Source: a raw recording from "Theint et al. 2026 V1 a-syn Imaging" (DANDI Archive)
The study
Lewy body dementias involve alpha-synuclein aggregates in cortical neurons and impaired visual perception. The authors inject primary visual cortex (V1) of Thy1-jRGECO1a mice with alpha-synuclein pre-formed fibrils, which seed aggregates, or a control solution, and image the awake mice through a cranial window over the following months, asking how the pathology affects spontaneous and visually evoked activity.

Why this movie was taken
It is one of many recordings in the collection, not chosen for what it shows, and may be uneventful. Mouse 969, awake and head-fixed, faces a black screen 5 months after injection; fibrils or control is not stated. Two-photon imaging, upper layers of V1, depth not given. Left: jRGECO1a fluorescence, brighter when neurons and their processes fire; it does not report aggregates. Right: same field, dF/F against each pixel's 30th percentile in this clip, 0% black to +60% white; faint flickering grain is photon noise. Pixels 1.1 µm. Clip 0 to 59.6 s, 150 frames, each averaging 4 raw frames taken at 10 Hz (0.4 s), so fast events are blurred. Frames are smoothed and rigidly aligned; motion in depth and bleaching are uncorrected.

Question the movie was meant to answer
What spontaneous activity, if any, appears in this field without a visual stimulus, where and when?

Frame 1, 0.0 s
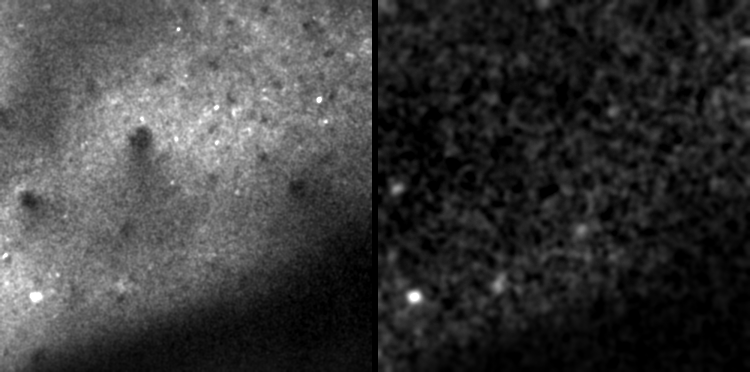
This is a patch of upper-layer visual cortex in an awake mouse. Excitatory neurons express jRGECO1a, and their cell bodies are embedded in neuropil, a dense felt of dendrites and axons. When a neuron fires, calcium enters through voltage-gated channels and the indicator brightens; it then fades as calcium is pumped out and unbinds, with a half-decay of only 0.11–0.18 s in Thy1-jRGECO1a mice [PMC6181368]. With only a black screen ahead, firing should come mostly from recurrent cortical circuits, thalamic input and the animal's arousal or movement. The recording asks which cells fire spontaneously, and whether singly or together, in tissue that may or may not carry fibril-seeded aggregates.

At the start few cell bodies are active, over a neuropil whose diffuse glow is raised by about 4%. One compact, roughly soma-sized structure is strongly active, reaching the top of the dF/F scale, and three other small spots are weakly raised, so somatic activity is sparse rather than synchronous. Many fine bright puncta show no matching dF/F signal; they may be process cross-sections with high resting fluorescence, or indicator accumulated in lysosomes, which is documented in these mouse lines [PMC6181368]. The larger dark holes are probably vessels, and the broad dark margin is perhaps shadowed by a large surface vessel, so silence there is uninformative.

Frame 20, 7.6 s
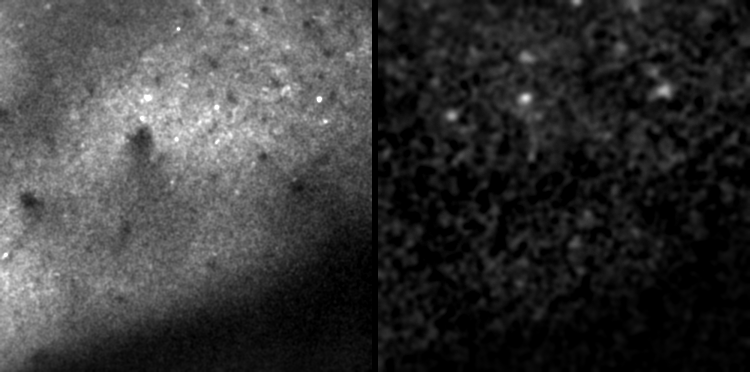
Small numbers of neurons take turns firing, some alone and some together. The soma that was strongly active at the start has lost its signal by 1.2 s, while a source above the left-hand vessel, weak at first, saturates at 0.4 s and rises again at 1.2 s, so it probably fires at least two bursts.

The strongest coactivity comes at 5.6 s in the upper tissue. A source up and right of the central vessel, already active alone at 2.4 s, brightens with two neighbours spaced about 55 µm apart, one of which saturates dF/F. At that spacing they are probably separate cells, and shared input or local excitation could recruit them. Another cell, between the two left vessels, peaks at 6.4 s and is gone by 7.2 s. By 7.6 s several more sources light in the upper tissue, the strongest just above the central vessel.

Two of the weakly active spots from the first frame brighten again together at 5.2 s; they may share input, but two coincidences could be chance. At 6.4 s a faint patch several cell widths across rises near one of them, and at 6.8 s a thin oblique streak crosses that area, probably a stretch of active dendrite or axon. The whole dF/F background also shifts between frames, which could be shared neuropil activity or slight depth motion.

The brightest fixed puncta stay lit without dF/F change, favouring autofluorescence or static indicator.

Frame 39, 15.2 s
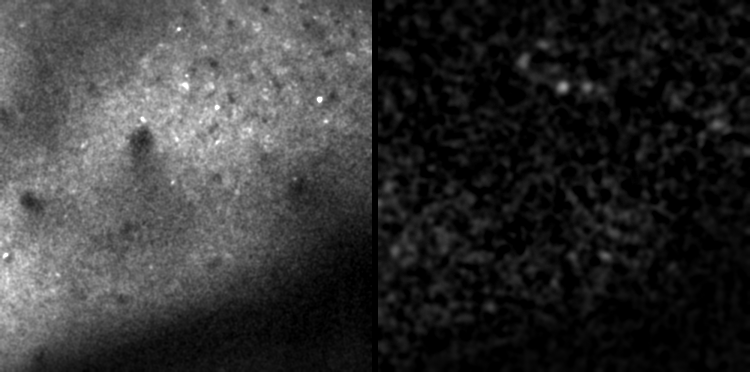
Firing stays sparse and keeps moving between cells, and one neuron fires a short series of bursts. The group lit at 7.6 s has faded by 8.8 s, including the compact source just above the central vessel, whose raw fluorescence also drops. At 9.2 s the lower-left site that opened the recording saturates again and fades by 10.0 s, so the same cell has probably fired twice.

A source to the right of the central vessel then brightens at 10.0, 11.2 and 12.8 s, falling back toward baseline between peaks. Separate spike bursts 1.2 to 1.6 s apart explain this better than one sustained burst, since a single transient halves within about 0.2 s in these mice. The strongest source of this stretch is another upper-tissue cell, which saturates dF/F at 12.0 s and has gone by 12.4 s. Weaker sources join briefly elsewhere, including one near the lower left at 10.0 s and one between the two left vessels at 11.2 s.

At 14.0 s almost nothing is active, then a small cluster in the upper tissue lights at 15.2 s. One member matches the source seen at 8.8 s and another the cell that saturated at 12.0 s, so both are probably firing again. Neighbours active together may share input, or be processes of one neuron. The diffuse background rises at 9.6–10.0 and 12.4–12.8 s; neuropil activity or depth motion could explain this.

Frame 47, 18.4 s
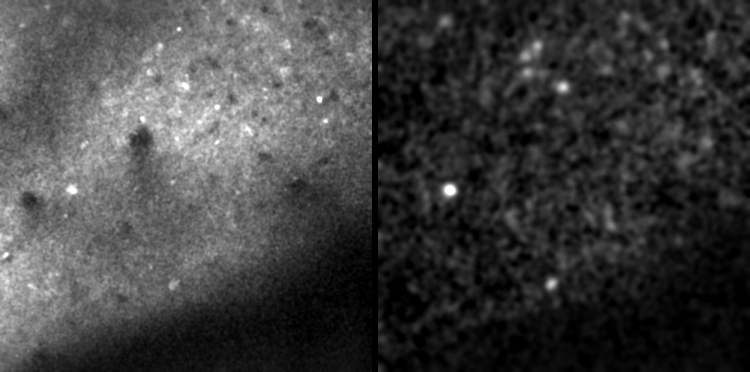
Firing remains sparse, but activity in the upper tissue comes and goes as a group. Several members of the cluster are raised at 15.2 and 15.6 s, absent from 16.4 to 17.2 s, and back at 18.0 and 18.4 s. In the gap, one source right of the central vessel flares at 16.4 s and fades by 16.8 s, then a close neighbour brightens at 17.2 s. Alternating local groups could produce this. The diffuse dF/F background also drops at 16.8 and 17.2 s and rises at 18.4 s, so cells and neuropil may share a fluctuating drive, though the tissue moving in depth is not excluded.

The clearest firing is at 18.4 s, when a compact source beside the left vessel jumps to the top of the scale after only a faint rise at 18.0 s. It sits where a cell fired at 6.4 s, so the same neuron has probably burst twice. The upper cluster is visible at both times, which favours a fast calcium transient over refocusing. A second source brightens near the dark margin.

One bright upper punctum overlaps a cluster member and changes with it, so not all such puncta are static, as I suggested earlier.

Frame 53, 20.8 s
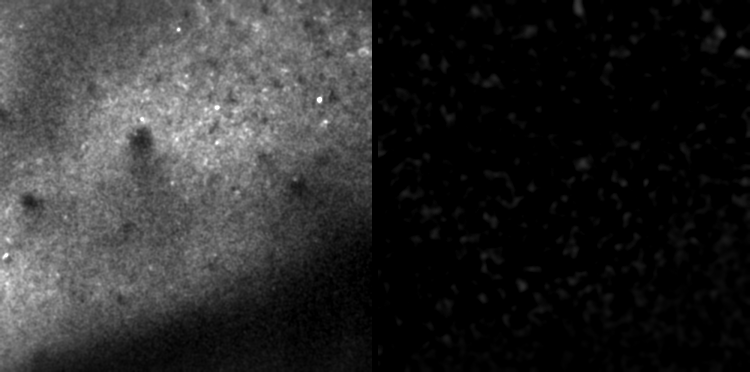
The field passes through its most widespread firing so far, then its diffuse signal falls. At 18.8 and 19.2 s about ten compact sources are raised at once, scattered from the upper tissue to the lower margin. The cell beside the left vessel is already weaker at 18.8 s and almost gone by 19.2 s, while the source near the dark margin peaks at 18.8 s. A neighbour closer to the left vessel rises at 18.8 s and stays up through 19.6 s. In the upper right, one source lights at 19.2 s and an adjacent one is strong at 20.0 and 20.4 s; these could be two cells or parts of one. So many near-coincident sources suggest a shared drive, perhaps arousal, but fine structure is least stable at 18.8 s, so brief tissue motion may reveal some of them.

The diffuse signal then slides from about 7% above its usual level at 20.0 s to 5% below it at 20.8 s. The dF/F picture goes dark because values below baseline are shown as black, so this is a modest, graded fall. Fine structure stays in place and small puncta keep their contrast, which argues against changed light or a large depth shift and favours a shared drop in neuropil calcium. A small depth movement is still possible.

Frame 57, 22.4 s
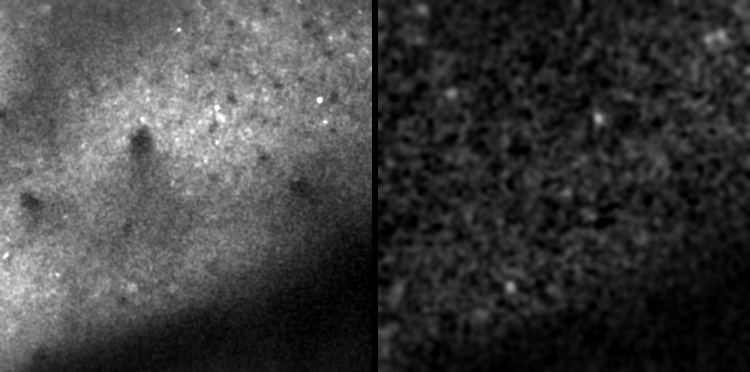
The diffuse neuropil signal reaches a trough and then rebounds, and a few neurons stand out as it rises. It lies about 9% below its usual level at 21.2 s, is still 8% below at 21.6 s, has nearly recovered by 22.0 s and is 6% above at 22.4 s. The fine pattern of puncta and cell-sized gaps stays as stable through the trough as elsewhere in the recording, so the brain need not have shifted. A brief, shared lull in the activity of axons and dendrites, followed by a rebound, is the simpler reading. In other V1 recordings, neuropil calcium fluctuates coherently over at least 200 µm and its coherence depends on brain state [PMC5519560]. Behaviour was not recorded with this movie, so arousal or movement as the trigger is a guess.

The best candidate for a firing neuron is a compact source right of the central vessel, absent at 21.6 s, clear at 22.0 s and brighter at 22.4 s. It appears in raw fluorescence beside a punctum that barely changes, and it lies where a source brightened at 17.2 s, so renewed spiking is likely. By 22.4 s another source lights near the dark margin, with weaker ones in the upper tissue.

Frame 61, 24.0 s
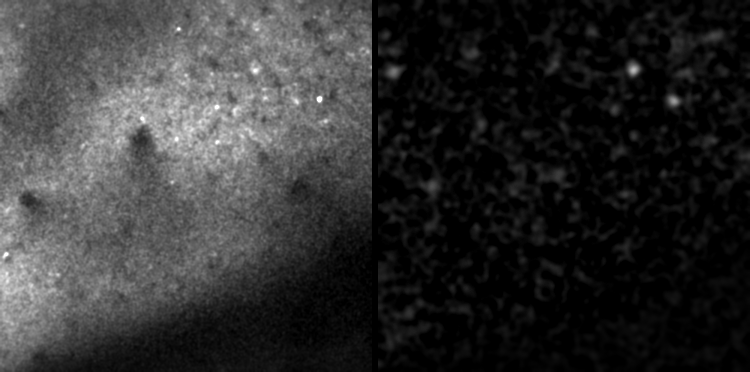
A local group of neurons fires together in the upper tissue, the clearest local coactivity yet. At 23.6 s about seven compact sources are raised within one patch, two of them at the top of the scale; one weaker member was already faintly up at 23.2 s. Three of the members, including both saturated ones, are the same sites that were active together at 5.6 s, so this looks like a recurring set of cells with shared input or mutual excitation. By 24.0 s the two strongest persist at about 70% of their peaks, while most others are nearly gone. jRGECO1a in these mice halves within about 0.2 s, so those two probably kept spiking into the next frame.

The diffuse signal rises around the group and not in the lower tissue, which stays quiet. A rise confined to the active region suits local neuropil activity better than depth motion, and the brightest fixed punctum nearby barely changes.

Earlier, the source right of the central vessel is gone by 22.8 s as another, about 30 µm away, lights for a single frame at the site that burst repeatedly from 10.0 to 12.8 s. Different neurons taking turns explains this without a focus shift, because 0.4 s is long enough for one transient to clear.

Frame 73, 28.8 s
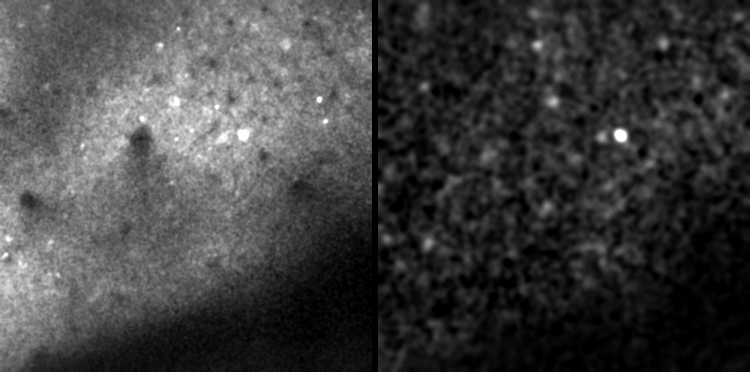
Firing thins out after the group event, passes through single cells, then returns at several sites at once. The two upper-tissue sources still lit at 24.0 s are gone by 24.8 s, and only faint signals appear at 25.6 s. A compact source near the right edge is strong at 26.4 s, when the diffuse signal is about 6% below its usual level, dimmer at 27.2 s and gone by 28.0 s. It fades while the background rises, so a calcium transient being cleared explains it better than shared dimming or refocusing. At 27.6 s an oblique, elongated signal about 25 µm long flares below and right of the central vessel for one frame, probably a stretch of active dendrite or an obliquely cut cell.

The strongest firing comes right of the central vessel, at the site that burst from 10.0 to 12.8 s. It and a close neighbour are both raised at 27.6 s; it then weakens, recovers at 28.4 s and saturates dF/F at 28.8 s, standing out in raw fluorescence too, with the neighbour again weaker beside it. They could be two cells or a cell and its process. Scattered sources in the upper tissue and at lower left join at 28.8 s. Shared input or arousal could recruit them together, but the background rises across the field and the fine structure is less stable here, so tissue motion may reveal the weaker ones.

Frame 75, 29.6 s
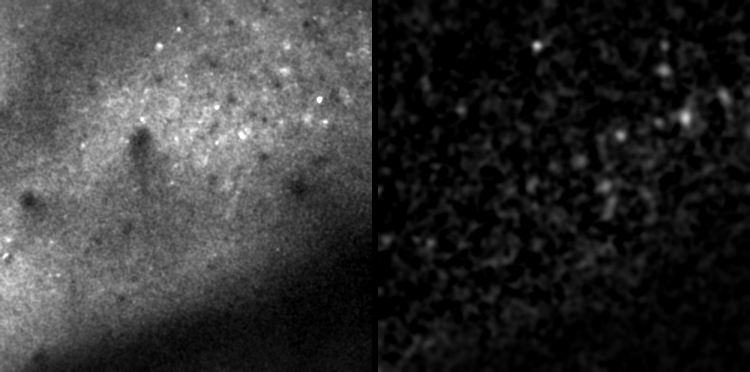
Firing shifts from one dominant source to a looser set of neurons in the right half of the field. The source right of the central vessel still saturates dF/F at 29.2 s, then is weak by 29.6 s, and its dimmer neighbour is gone. That fits a spike burst ending and its calcium being cleared.

At 29.2 s two sources farther right and up become strong. Both remain at 29.6 s, the upper one dimmer, as another lights near the right edge. Local excitation could link these cells, but shared input with different burst timing is equally possible. A short elongated signal below the first source may be a stretch of active dendrite or axon.

The diffuse background falls throughout, and the dark gaps and right-hand vessel look sharper by 29.6 s, so a depth shift could hide or reveal some sources. One upper-tissue source stays bright despite the falling background, so it is more likely firing than I suggested for the weaker sources at 28.8 s.

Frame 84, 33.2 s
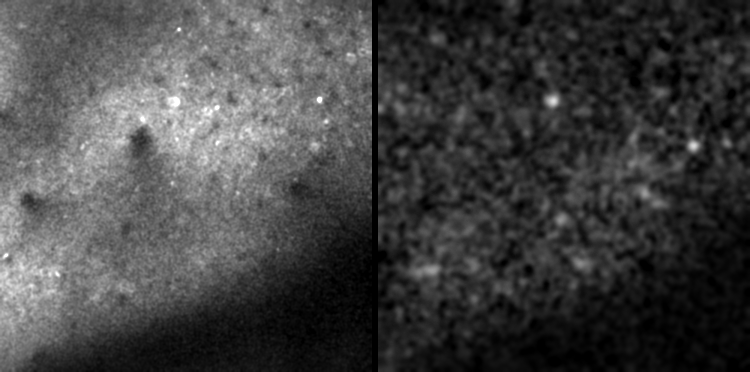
Firing drains out of the field, the diffuse signal dips again, and neurons fire both during the dip and as it lifts. By 30.4 s the right-hand group has mostly faded. One of its members is dimmer as a close neighbour brightens, and a source left of the central vessel, faint at 29.6 s, peaks. Most are gone by 30.8 s, though the persistent upper-tissue source declines more slowly, still faint at 31.2 s. jRGECO1a clears far faster than that, so its spiking probably tapered off.

From 31.6 to 32.8 s the diffuse signal sits roughly 2 to 6% below its usual level, which shows as almost black dF/F, yet a source at the top edge stays bright throughout and one at upper right joins at 32.4 s. At 33.2 s the signal jumps to about 8% above, most strongly in the lower tissue. Fine structure stays stable through the dip, and the rebound is uneven, so a lull and return of neuropil activity is likelier than brain displacement. Movement or arousal could drive it, but neither was measured.

At 33.2 s a soma-sized source up and right of the central vessel saturates dF/F and stands out in raw fluorescence, most likely a spike burst. Another lights near the right edge. Weaker patches at lower left are probably part of the neuropil rise.

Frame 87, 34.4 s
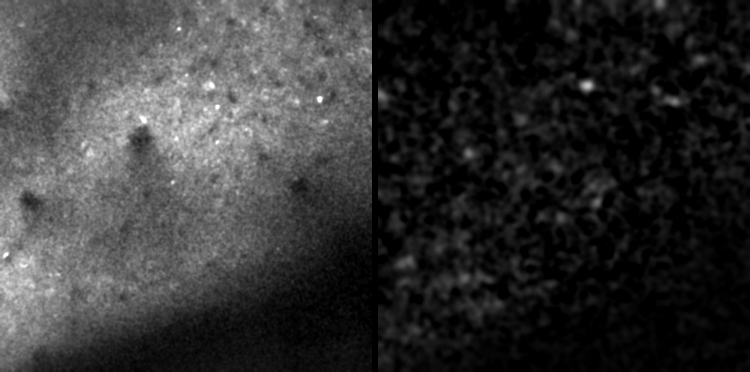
As the rebound subsides, firing returns to a few neurons active in turn. The clearest lies below and to the right of the central vessel. It is faint at 33.2 s, peaks at 33.6 s and fades through 34.0 and 34.4 s while keeping its position. This fits a short spike burst with a few later spikes, followed by calcium clearance. A source left of that vessel appears at 34.0 s and is weaker at 34.4 s, while one to its right lasts a single frame. In the upper tissue, another source is faintly raised at 34.0 s and reaches the top of the scale at 34.4 s, where it stands out in raw fluorescence as the background falls. It lies where members of the recurring upper group fired at 5.6 and 23.6 s, so it is probably one of those cells.

The source that saturated at 33.2 s falls to about half by 33.6 s and is gone by 34.0 s, and the one near the right edge falls to a third in the same frame. With a half-decay of 0.11–0.18 s in these mice [PMC6181368], that is what the end of a spike burst should look like at this frame rate, and no focus shift is needed.

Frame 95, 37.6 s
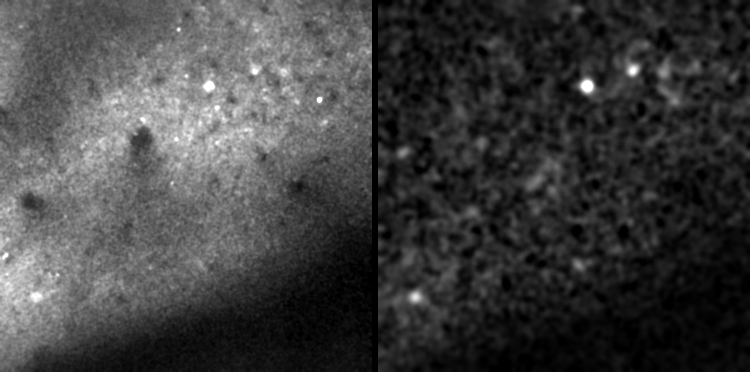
One neuron in the upper tissue fires repeatedly, and sources elsewhere join its last burst. Its signal at 34.4 s is halved by 34.8 s and absent at 35.2 s and through 36.0 s. It then saturates dF/F at 36.4 s, weakens by 37.2 s and saturates again at 37.6 s. The partial fall and rise suggest one run of spikes tapering before another adds calcium. The 36.4 s peak stands far above its surroundings while the diffuse background is near its usual level, so field-wide brightening cannot explain it.

At 37.6 s a neighbour about 50 µm to its right lights strongly. These two sites also fired together at 5.6 and 23.6 s, so a third coincidence makes chance unlikely and points to shared input or a connection between the cells. A distant source at lower left, faintly raised at 37.2 s, is strong too; it is the site that fired at 0.0 and 9.2 s, and its link to the upper pair may be chance.

A weaker source between the two left vessels is raised at 34.8 and 36.0 s and becomes a broader patch at 36.4 s, perhaps local neuropil activity.

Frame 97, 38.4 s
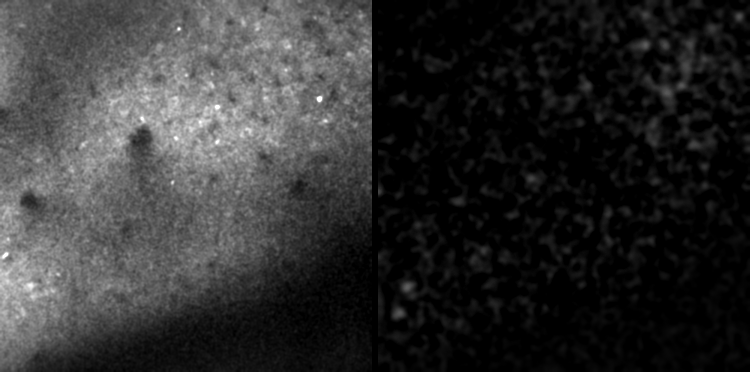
The burst that joined several sources at 37.6 s winds down as the diffuse signal falls. By 38.0 s the repeatedly active upper-tissue source and its right-hand neighbour are weaker, at roughly 60 to 70% of their peaks. Calcium clearance alone would leave less after 0.4 s, so some spiking probably continued. Activity also spreads along the recurring group: the upper-tissue source that brightens farther right is its third member, seen with these two at 5.6 and 23.6 s, here following them by one frame. A compact source appears below the central vessel, where a faint elongated patch lay at 37.6 s. That could be a cell body joining its own processes, or separate elements. At lower left, the bright source gives way to a weaker one beside it, more likely a neighbour than the same cell decaying.

Between 37.6 and 38.4 s the diffuse signal drops from about 6% above its usual level to 2% below, and the compact sources have faded with it. Fine structure is unchanged, so this is more likely cells and neuropil quietening together than depth motion. Weak signal survives at upper right and lower left.

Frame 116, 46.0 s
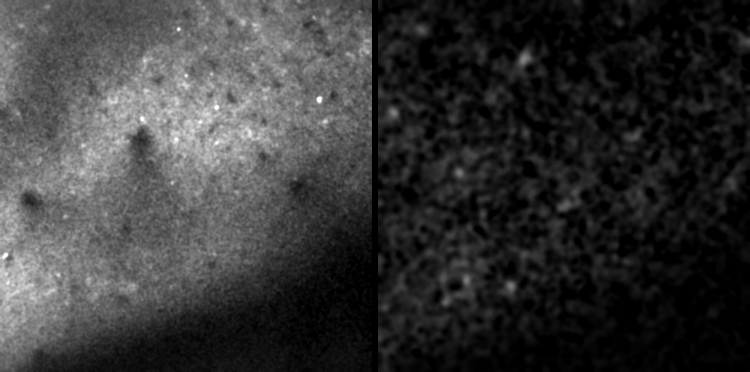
Neurons can fire strongly while the neuropil is quiet. The fall that began at 38.4 s reaches the deepest trough so far at 39.2 s, about 10% below the usual level, when hardly any source is visible. It has reversed by 40.0 s, is above the usual level at 40.4 s and then sinks again. At 42.0 s a compact source near the lower margin flares almost alone. At 42.4 and 43.6 s the diffuse signal is lower in the upper tissue than in the lower and left parts, which suits regional neuropil activity, though a slight tilt of the tissue is possible.

Between 44.4 and 45.2 s the diffuse signal is again 5 to 7% down, yet two compact upper-tissue sources stand out in both dF/F and raw fluorescence, so they are probably firing. The one above the central vessel is faintly raised at 43.6 s, beside a close neighbour, is clear from 44.8 s and remains at 46.0 s. Lasting over a second in an indicator that halves within 0.2 s, it must reflect continued or repeated spiking. The upper-right source, raised on and off since 42.8 s, is gone by 45.6 s.

As the background recovers at 46.0 s, weaker sources appear between the two left vessels and at lower left.

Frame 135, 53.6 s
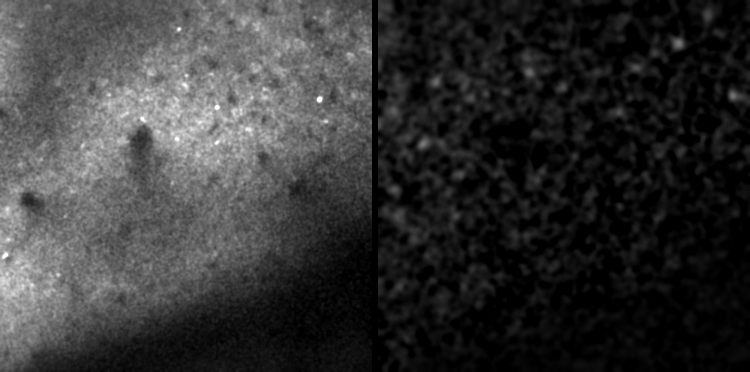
Individual neurons keep firing strongly across high and low phases of the neuropil signal. The source above the central vessel pauses at 46.4 s, fires again from 47.2 to 48.4 s with its peak at 48.0 s, and has faded by 48.8 s, while the diffuse signal is still raised. The dip at 49.6 s therefore did not hide it; the burst had already ended. It returns at 51.2 s, so this neuron probably fires in separate runs.

At 47.2 s a source near the right edge saturates dF/F and looks roughly ring-shaped in raw fluorescence, as expected for a cell body whose nucleus holds little indicator. It is gone by 48.4 s. At 51.2 s two other soma-sized sources, one in the upper tissue and one at upper right, are active together and obvious in raw fluorescence, so firing is likely. They match cells that fired at 33.2 and 26.4 s. Shared input is possible, but their other bursts mostly did not coincide.

Most sources have faded by 52.4 s. At 52.8 and 53.2 s an upper-tissue cell from the cluster of 15.2 to 18.4 s saturates dF/F over a slightly low background, joined by one at upper right, and by 53.6 s only weak, scattered sources remain.

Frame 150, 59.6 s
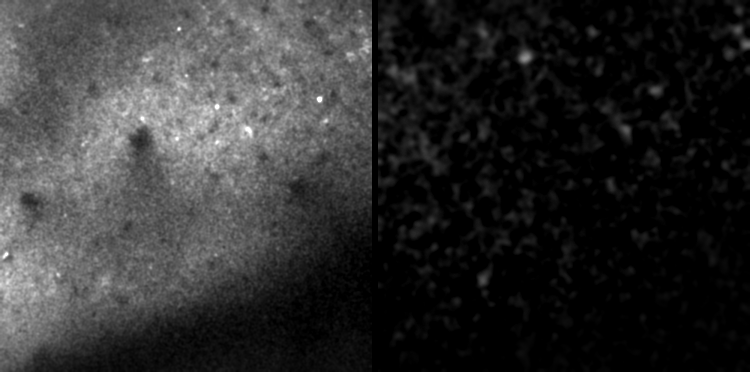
The recording ends as it began, with a few neurons taking turns to fire. At 54.8 s, with the diffuse signal about 5% down, a soma-sized cell just left of the central vessel saturates dF/F and decays through 55.2 s, a spike burst amid quiet neuropil. Two sources at upper right are lit at 56.0 s. At 57.2 s a source at right and one at the lower left edge are strong, and at 57.6 s a cell up and left of the central vessel saturates dF/F and stands out in raw fluorescence. Its signal is largely cleared by 58.0 s, when an upper-tissue cell last seen at 51.2 s and a source below it light instead.

At 59.6 s the source above the central vessel that fired at 48.0 and 51.2 s is raised again, with an elongated one to its right and a right-edge site seen at 57.6 s.

Across the minute, spontaneous firing is sparse and mostly in the upper tissue, with local groups and repeated bursts at the same sites. More cells fire when the diffuse signal is high: about five sources per frame in the brightest phases and one in the dimmest. Fine structure and small puncta stay constant through the dips, so these probably reflect shared neuropil activity more than motion in depth. Nothing here distinguishes fibrils from control.

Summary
Excitatory neurons in this awake mouse's visual cortex fire sparsely without a visual stimulus. Spiking lets calcium in, jRGECO1a brightens, and clearance dims it within about 0.2 s in these mice [PMC6181368], so sources outlasting a frame or two are probably still spiking. Small sets of sources take turns, and many sites recur: a lower-left cell at 0.0, 9.2 and 37.6 s, one beside the left vessel at 6.4 and 18.4 s, one right of the central vessel in bursts at 10.0–12.8, 22.8 and 28.8–29.2 s, and one above that vessel repeatedly from 43.6 to 59.6 s. Three upper-tissue sites about 55 µm apart fire together at 5.6, 23.6 and 37.6–38.0 s. About ten sources are raised at 18.8–19.2 s, the most widespread firing. The diffuse neuropil signal also rises and falls across the field, from about 8% above to 10% below its usual level, with the deepest troughs at 21.2 and 39.2 s. More sources are active when it is high. These dimmings probably reflect shared neuropil activity. Recurrent input and arousal are plausible drivers, but neither was measured.

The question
Largely answered for this field. Spontaneous activity is present throughout the minute as compact, transient sources, about 70% of them in the upper tissue, with others around the central vessel, at lower left and near the right edge. The clearest are at 0.0–0.4, 5.6, 12.0, 18.4, 23.6, 28.8–29.2, 36.4–37.6, 47.2, 51.2, 52.8–53.2, 54.8 and 57.6 s. Local coactivity is best supported in the recurring upper group. Coordination across the field is seen in the diffuse signal and, weakly, in the number of active cells. No event recruits most cell bodies. The dips at 20.8–21.6, 31.6–32.8 and 38.4–39.6 s are small and only look black because dF/F is cut at baseline; cells still fire in some of them. Brief tissue motion may have affected 18.8 and 28.8–29.2 s. The dark margin, 0.4 s averaging and one plane prevent spike timing, a complete cell count or any fibril-versus-control conclusion.

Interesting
1. Three upper-tissue sites fire together on three occasions. Their pairwise correlations (0.46 to 0.69) are among the highest of all pairs of sites followed and exceed every time-shifted comparison. They may share input or excite each other. Confidence is high that they recur together, low for the cause. Longer volumetric recordings, with aggregate labelling afterwards, could test whether such cells carry or adjoin aggregates.

2. The diffuse signal falls by about 11% between its brightest and dimmest phases, while small puncta keep their contrast (ratio 0.99, 95% interval 0.94–1.04) and fine structure stays in place. Changed light should dim puncta too, and a large depth shift should alter them. Shared neuropil activity is therefore favoured, as in other V1 recordings where neuropil is coherent over at least 200 µm [PMC5519560]. Fluctuations of similar size appear in this mouse at 3 months and in another mouse. Confidence is moderate; a small depth movement remains possible. A calcium-insensitive second fluorophore with running and pupil tracking would separate these.

3. Several tiny puncta stay bright through the dimmings. They could be lipofuscin or, more likely, jRGECO1a trapped in lysosomes, which is documented in Thy1-jRGECO1a mice [PMC6181368] and gives high, poorly responsive fluorescence [PMC4846379]. Nothing here identifies them as aggregates. Confidence is moderate that they are static, low in their identity. Spectral imaging, indicator-negative littermates and LAMP1 and phospho-synuclein staining would distinguish these.

